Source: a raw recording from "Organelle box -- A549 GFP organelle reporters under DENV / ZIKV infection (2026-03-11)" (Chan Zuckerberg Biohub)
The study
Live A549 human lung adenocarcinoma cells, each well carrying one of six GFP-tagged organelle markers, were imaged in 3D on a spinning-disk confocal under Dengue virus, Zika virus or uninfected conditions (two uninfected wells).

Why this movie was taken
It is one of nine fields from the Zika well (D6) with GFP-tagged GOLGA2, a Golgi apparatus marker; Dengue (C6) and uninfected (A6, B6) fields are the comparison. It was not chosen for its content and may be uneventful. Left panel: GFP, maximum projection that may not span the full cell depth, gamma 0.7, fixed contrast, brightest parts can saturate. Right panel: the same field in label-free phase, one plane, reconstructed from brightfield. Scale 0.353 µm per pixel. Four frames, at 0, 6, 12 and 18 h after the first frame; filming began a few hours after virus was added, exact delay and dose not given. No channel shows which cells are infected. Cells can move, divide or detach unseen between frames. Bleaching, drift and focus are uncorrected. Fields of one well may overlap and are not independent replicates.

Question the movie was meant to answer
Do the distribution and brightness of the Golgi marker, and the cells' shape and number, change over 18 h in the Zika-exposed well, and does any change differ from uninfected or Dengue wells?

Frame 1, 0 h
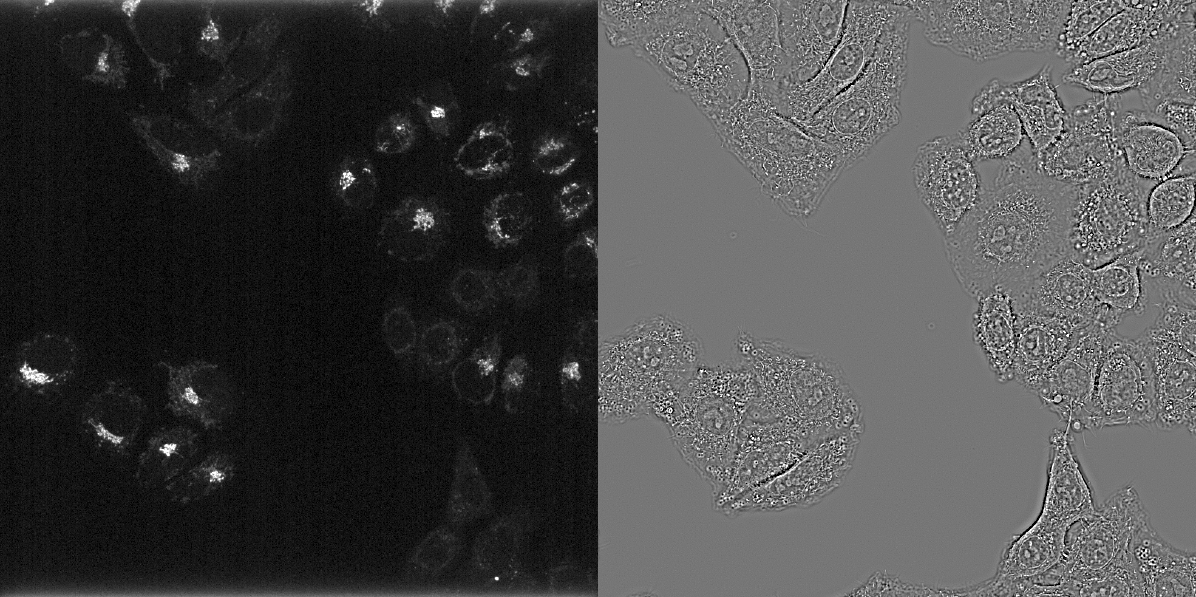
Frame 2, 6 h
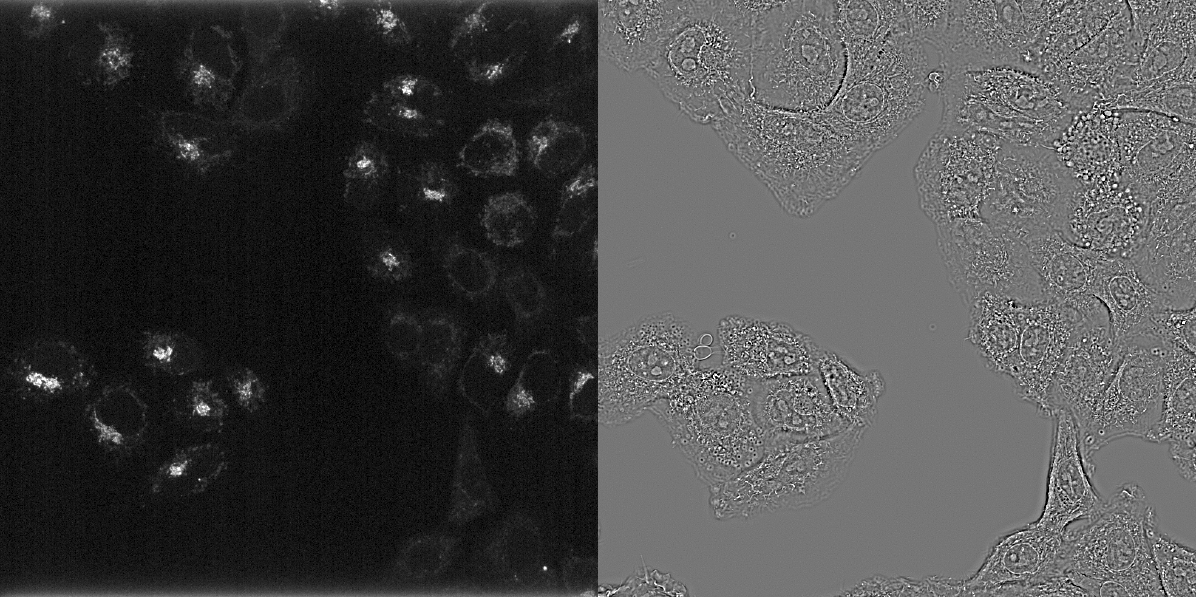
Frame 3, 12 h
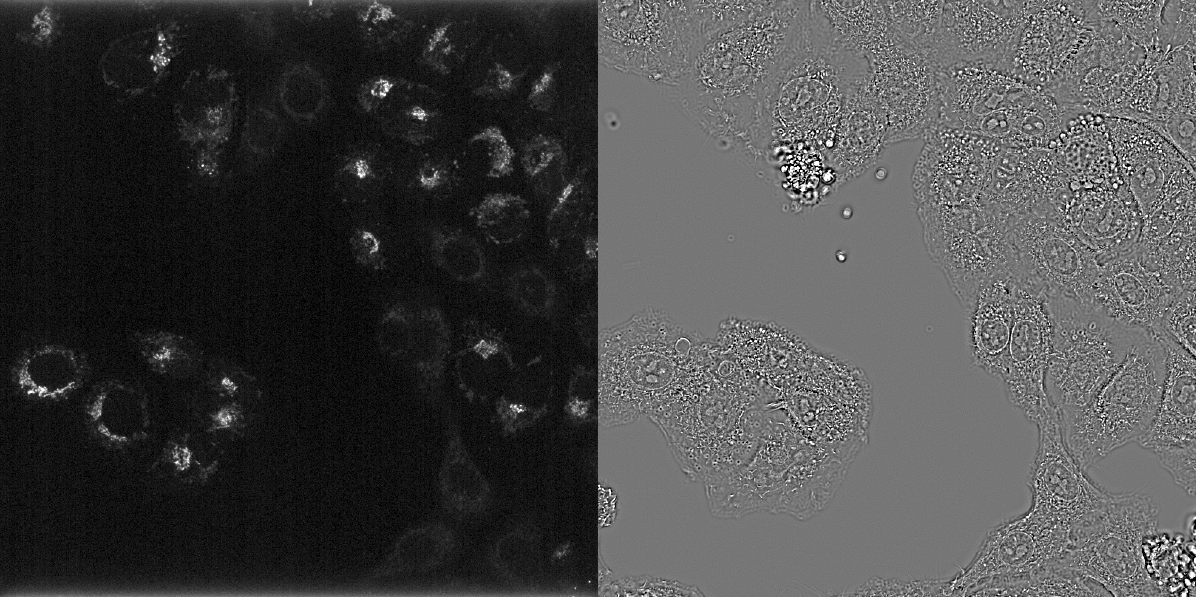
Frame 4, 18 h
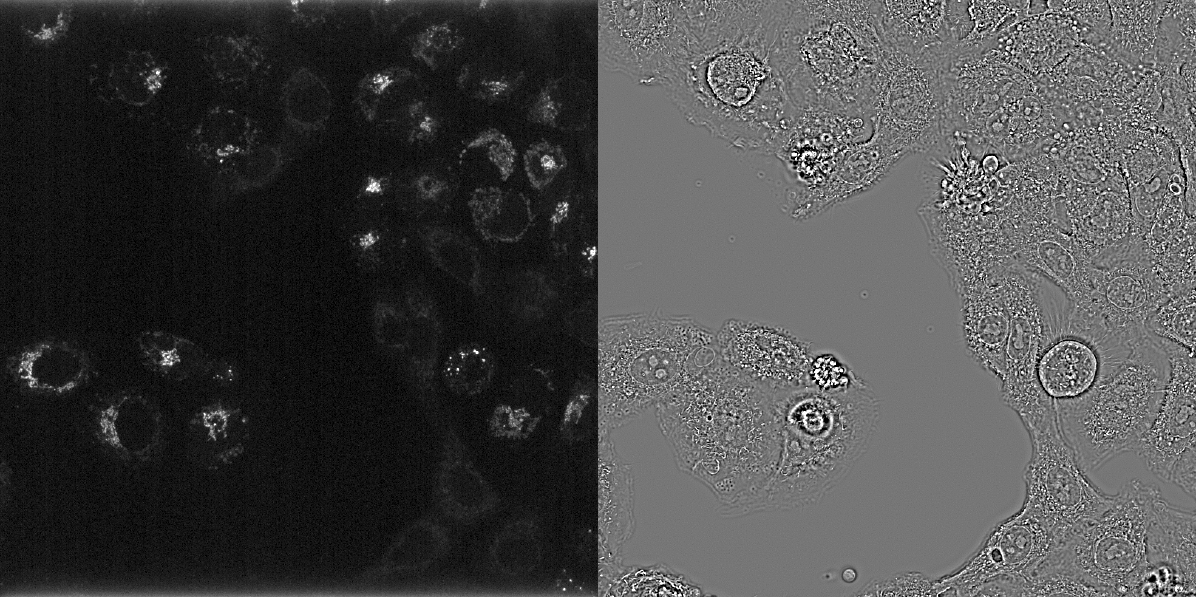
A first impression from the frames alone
Golgi wraps a dense, ring-bordered body where another organised Golgi is missing: possible engulfed cell. Seen: at 18 h phase shows a dense centre inside a sharp ring, with GOLGA2 around a dark space at the same place. Six organised Golgi at 12 h become four, but only one blebbed remnant is visible. Established: epithelial cancer cells can take up dying neighbours or live ones (entosis), and a large internalised body displaces host organelles. Inference: the second missing cell may be inside its neighbour. A large vacuole, a retracting cell on top, or a cell that moved or detached would also fit.

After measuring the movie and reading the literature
Dense body in a neighbour: engulfed dying cell?
In one spot of a Zika-exposed well, a dense, ring-bordered body appeared within the outline of a spread cell after two neighbouring cells could no longer be found; it may be a dying neighbour taken up or lying on top, but these flattened images cannot tell which.

What could not be tested comes first. Enclosure needs z-sections or membrane and DNA markers, and these movies have none. The GFP is a maximum projection and the phase a single plane, so an object above, below or inside a cell looks the same; the projection alone could place a Golgi over an unrelated body. Frames are 6 h apart, so a cell could leave unseen.

What is seen (one event). In a small island of A549 cells in a Zika-exposed well, six organised Golgi at 12 h become four at 18 h, plus a blebbed remnant with a trace of GOLGA2. The exact count depends on threshold; the fall does not. The two lost Golgi belonged to cells that were clearly separate at 6 h. In their place phase shows a dense core within a ring about 13-14 µm across. A spread cell's margin surrounds it, with an apparent nucleus just below.

What is not seen. The Golgi does not wrap the ring-bordered body: 90% of the bright signal lies inside the ring, over the core, and the central gap is about 3 µm. The signal equals one Golgi, not two. A nearby Golgi already looked hollow at 12 h.

Best reading, inferred. The remnant is one lost cell and the body is probably the other, taken up by the spread cell (35%) or resting on it (30%). In 29 dense detections across six movies, only this one and one in DENV_7 carry so much organised Golgi signal; most others are punctate or dim. That fits a living cell's Golgi lying near a corpse. Against it, the signal inside the ring may be the body's own Golgi, two earlier blebbing-cell views in ZIKV_4 also show a compact Golgi, and only one nucleus was clear in the lost pair's area at 12 h. A vacuole or contracted cell with unseen detachment remains at about 25%. ZIKV_7 shows corpse-like lumps beside, not under, a neighbour's Golgi. Two uninfected movies show neither form but are too few to implicate virus, and infection is not marked.

Literature. The record has no paper. The nearest paper opened describes entosis in adherent tumour cells with vacuole and displaced nucleus; airway epithelium is known to engulf apoptotic cells; Zika-induced blebbing is reported in RIG-I-deficient A549. At most the setting is new.

Decisive check: the archive's 3D phase stack, then real membrane and DNA dyes at short intervals.

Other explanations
1. Rounded or condensed cell on top, keeping its own Golgi: about 30% (included in the 65%). For: GFP sits inside the ring; the nearest 12 h Golgi, (225,418), is about 10 px away. Against: the host would then show only dim Golgi elements; most dense bodies here have punctate or dim GOLGA2.
2. The surviving cell's own vacuole or contracted centre, with the other cell detached: about 25%. For: one Golgi's worth of GFP; a cell can detach unseen in 6 h. Against: layered, high-contrast core, and an apparent separate nucleus outside the ring.
3. Entosis of a live cell: under 10%, within the taken-up share. For: round body in a moat, host nucleus to one side. Against: no entry seen, no clear crescent nucleus, small core.
4. Dividing cell: under 5%. Rounded cells such as main (480,365) and uninf2_0 frame 1 are larger uniform discs with scattered Golgi spots.
5. Imaging artefact: about 5%. Reconstruction ringing around a dense object could make part of the ring, but the object is discrete.

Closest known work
Nearest, PMC5624876 (passages read): entosis in adherent A431 and MCF7 at 1.5-2%, with a rounded inner cell in a large vacuole and a crescent outer nucleus; the outer cell's Golgi is needed for invasion. Same: round body in a moat, nucleus to one side. Differs: enclosure shown by electron microscopy, other cells, no virus.
PMC7448217 (passages read): airway epithelial cells engulf apoptotic cells. Differs: primary cells, no Golgi marker, no virus.
PMC5505699 (opened, no match for A549 or Golgi; abstract): mitosis-driven entosis in adherent human cells.
PMC10837083 (abstract only): neighbouring enterocytes clear Salmonella-infected cells.
PMC7349056 (passages read): Zika-induced shrinkage and blebbing in RIG-I-deficient A549, not wild type, at low dose; uptake not mentioned in passages read.
Left as new: at most the setting (A549, flavivirus-exposed well, Golgi marker), and only if uptake is real.

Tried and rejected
Summed GFP to test for two merged Golgi: one Golgi's worth, so no support. Hollow-Golgi count in six movies missed the target because its ring is open, so it is not a valid negative; hollow Golgi also occurred in an uninfected movie. Dense-body detection found the target but also rounded, dividing and granular cells, so it was used only as a denominator, not to compare wells. GFP against absolute phase contrast: correlation 0.46, best 0.51 at a 2-3 px shift, which shows overlap in projection, not depth; correlation with bright phase was only 0.11. Whole-frame drift estimate failed for one interval. My first version counted ZIKV_7 and DENV_7 as equal repeats; the recount supports only DENV_7 for Golgi over a dense body.

